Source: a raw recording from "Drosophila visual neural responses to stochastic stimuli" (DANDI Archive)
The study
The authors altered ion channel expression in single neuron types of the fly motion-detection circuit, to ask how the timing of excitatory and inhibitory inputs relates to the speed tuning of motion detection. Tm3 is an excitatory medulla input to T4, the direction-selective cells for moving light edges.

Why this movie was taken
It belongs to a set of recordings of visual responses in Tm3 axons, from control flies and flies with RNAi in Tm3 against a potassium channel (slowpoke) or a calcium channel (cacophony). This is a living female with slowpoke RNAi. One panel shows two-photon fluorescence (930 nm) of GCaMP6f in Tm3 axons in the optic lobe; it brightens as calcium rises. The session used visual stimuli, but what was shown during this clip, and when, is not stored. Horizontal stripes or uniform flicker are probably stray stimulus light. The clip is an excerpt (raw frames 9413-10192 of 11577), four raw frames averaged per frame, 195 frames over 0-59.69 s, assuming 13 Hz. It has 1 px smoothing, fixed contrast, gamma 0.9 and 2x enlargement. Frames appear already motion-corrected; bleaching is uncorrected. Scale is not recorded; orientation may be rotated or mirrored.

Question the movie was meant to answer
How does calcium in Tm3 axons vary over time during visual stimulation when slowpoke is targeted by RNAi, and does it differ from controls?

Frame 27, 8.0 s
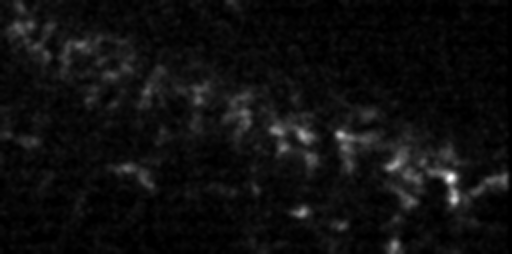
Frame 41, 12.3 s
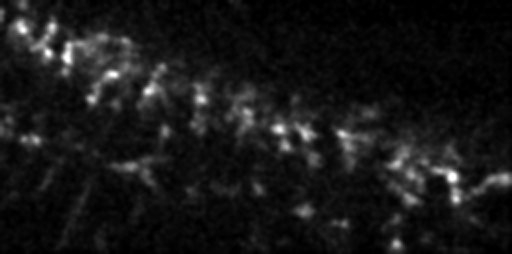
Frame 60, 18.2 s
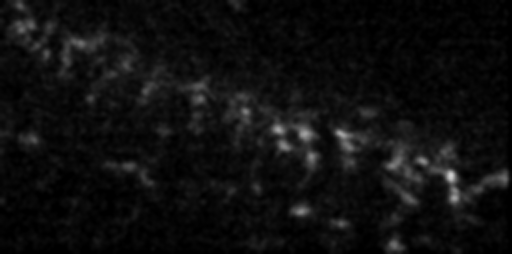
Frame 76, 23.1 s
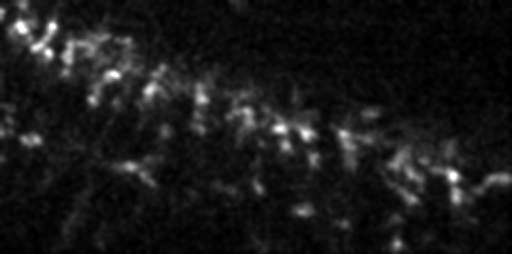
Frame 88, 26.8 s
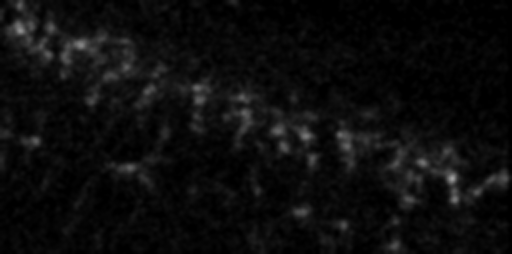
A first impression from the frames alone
Terminals at the hooked end flare or hold at the close of every episode while arched-end terminals fall. Seen: near 7.4, 17.5, 27.4, 37.5, 47.4 and 57.5 s the middle and hooked-end terminals brighten or hold while the arched end drops, and they fade about half a second later. The 47.7 and 57.8 s frames show it most plainly, with middle boutons near saturation and arched terminals dim. Opposite changes within one image rule out stray light, bleaching or a uniform focus shift. Inference: the return to steady light may be an ON step only for the part of the scene viewed by the hooked end. Alternatives are release from surround inhibition, or terminals at that end that repolarize more slowly. The background does not predict different offset behaviour between neighbouring Tm3 terminals.

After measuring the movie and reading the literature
One end of terminal row flares at stimulus end
In one fly of six, Tm3 terminals in one part of the image brightened or held as each of six activity episodes closed, while those at the other end responded mainly at the start; where each group looks on the screen could explain this, but that was not tested.

What cannot be tested comes first. The cause needs the stimulus log and receptive fields; neither is stored. The strongest wording, opposite changes at every close, came out against the reader: most arched-end tiles fall in 4 of 6 closes, and in the two most striking (27.4 and 47.4 s) nearly all of them rise. A strict opposite change holds in 3 of 6 closes and also at three other frames.

What is seen, in one fly: at 6 of 6 closes the hooked and middle terminals gain on the arched ones, and no comparable jump occurs elsewhere. Of 33 hooked/middle tiles, 31 rise in at least five closes; none of 34 arched tiles rises in all six. At 37.5 s only 19 of 33 hooked tiles rise, so it is a hold. A linear prediction from the arched end misses the hooked end by 3 to 7 SD. The start shows the reverse: the mean offset response exceeds the onset in 32 of 33 hooked tiles and 0 of 34 arched tiles, although at the fourth episode this holds in 1 of 33.

Shift, saturation and stray light do not account for it. Averaging four frames blurs latency but treats both ends alike; the jumps survive further averaging. The excerpt is a small part of the session.

Tm3 is an ON cell (PMC8891015). Stray light suggests flicker between steady gaps. Peaks at the close are taller when the preceding level is lower (rho -0.94, n=6), and the ends rank the closes alike. Both may react to one return to steady light, seen as a larger increment by the hooked end: about 55%. Against this, stray light did not significantly predict step size (p 0.21), and the hooked/arched ratio climbs through 6 of 6 episodes, as an adaptation difference would give. Adaptation or surround differences therefore keep about 35%. Slow repolarisation is unlikely, since the hooked end rises from a low point, though its decay ranges overlap.

0 of 5 other flies show the reversal; one slowpoke and one cacophony fly show weaker spatial differences, and three more show isolated ones. Nothing ties it to slowpoke.

The nearest opened paper (PMC8891015) already treats receptive-field position on the screen as a concern. What is left as new is a start/end reversal ordered along the terminal band in one fly. The source paper could not be opened.

Practical point (inference): check receptive-field position before averaging terminals or comparing offset kinetics between genotypes.

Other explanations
1. Regional differences in adaptation or surround inhibition, released at the close: about 35%. For: ratio climbs in 6 of 6 episodes; flare later or longer at 27.4 and 47.4 s. Against: shared ranking of closes and similar within-episode fluctuations; clear in one fly of six. Untested: no receptive fields. It overlaps with stimulus position, since cells near a screen edge have a different effective surround.
2. Slower repolarisation at the hooked end: about 5%. Against: the hooked end rises from a low point (0.123 to 0.374 and 0.159 to 0.391). For: one frame after the flare 0.67-0.81 of the hooked rise remains, against 0.46-0.75 at the arched end, ranges that overlap.
3. Movement, focus, saturation, stray light, scan-line timing: about 4%. Shifts of 0.3 px, saturation at most 3.2%, no background flare; scan timing is at most one 77 ms raw frame. Focus was not measured directly.
4. A slowpoke RNAi effect: about 1%. The two other slowpoke movies lack the reversal.

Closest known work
Nearest opened: PMC8891015 (passages). Same: Tm3 voltage correlates positively with luminance, and cells with receptive fields near the screen bezel were excluded to cover the full surround, so screen position is a known concern. Differs: single-cell voltage, no comparison of terminals at stimulus start and end. Left as new: only the spatially ordered start/end reversal among Tm3 terminals in one fly.
PMC10882054 (passages): Tm9 wiring and responses vary between columns, without spatial order; ours is ordered, in another cell type.
PMC11450186 (passages): luminance gain control in OFF-pathway Tm cells; theme only.
PMC13211874 (passages): C2/C3 feedback suppresses T4 full-field ON responses; relevant to rival 1, no Tm3 offset map seen.
PMC8967382 (passages) and PMC5435463 (passages): no match.
PMC7003801 (not openable): contrast adaptation; a lead only.

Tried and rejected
Lagged prediction with 1, 2, 4 and 6 taps did not remove the residual. Registration, saturation and corner light do not explain it. Step size against preceding level (-1.0) was set aside because the preceding level is part of the step; peak height was used, though regression to the mean among six values is still possible.
Processing: averaging four raw frames into 0.31 s hides the true order and latency and can make a one-frame delay look longer or shorter, but both ends share each frame; averaging again by two keeps the jumps at the closes. Projection is not involved (single plane). The excerpt covers 780 of 11577 raw frames, so other parts of the session could differ; an excerpt cannot create a change repeated at six closes. The regions were chosen after seeing the movie; tile counts use the same left/right split and are not independent of that choice. Tiles are not cells. In other movies the split along the band may not match the same visual axis.
Ten searches used; an eleventh was refused.

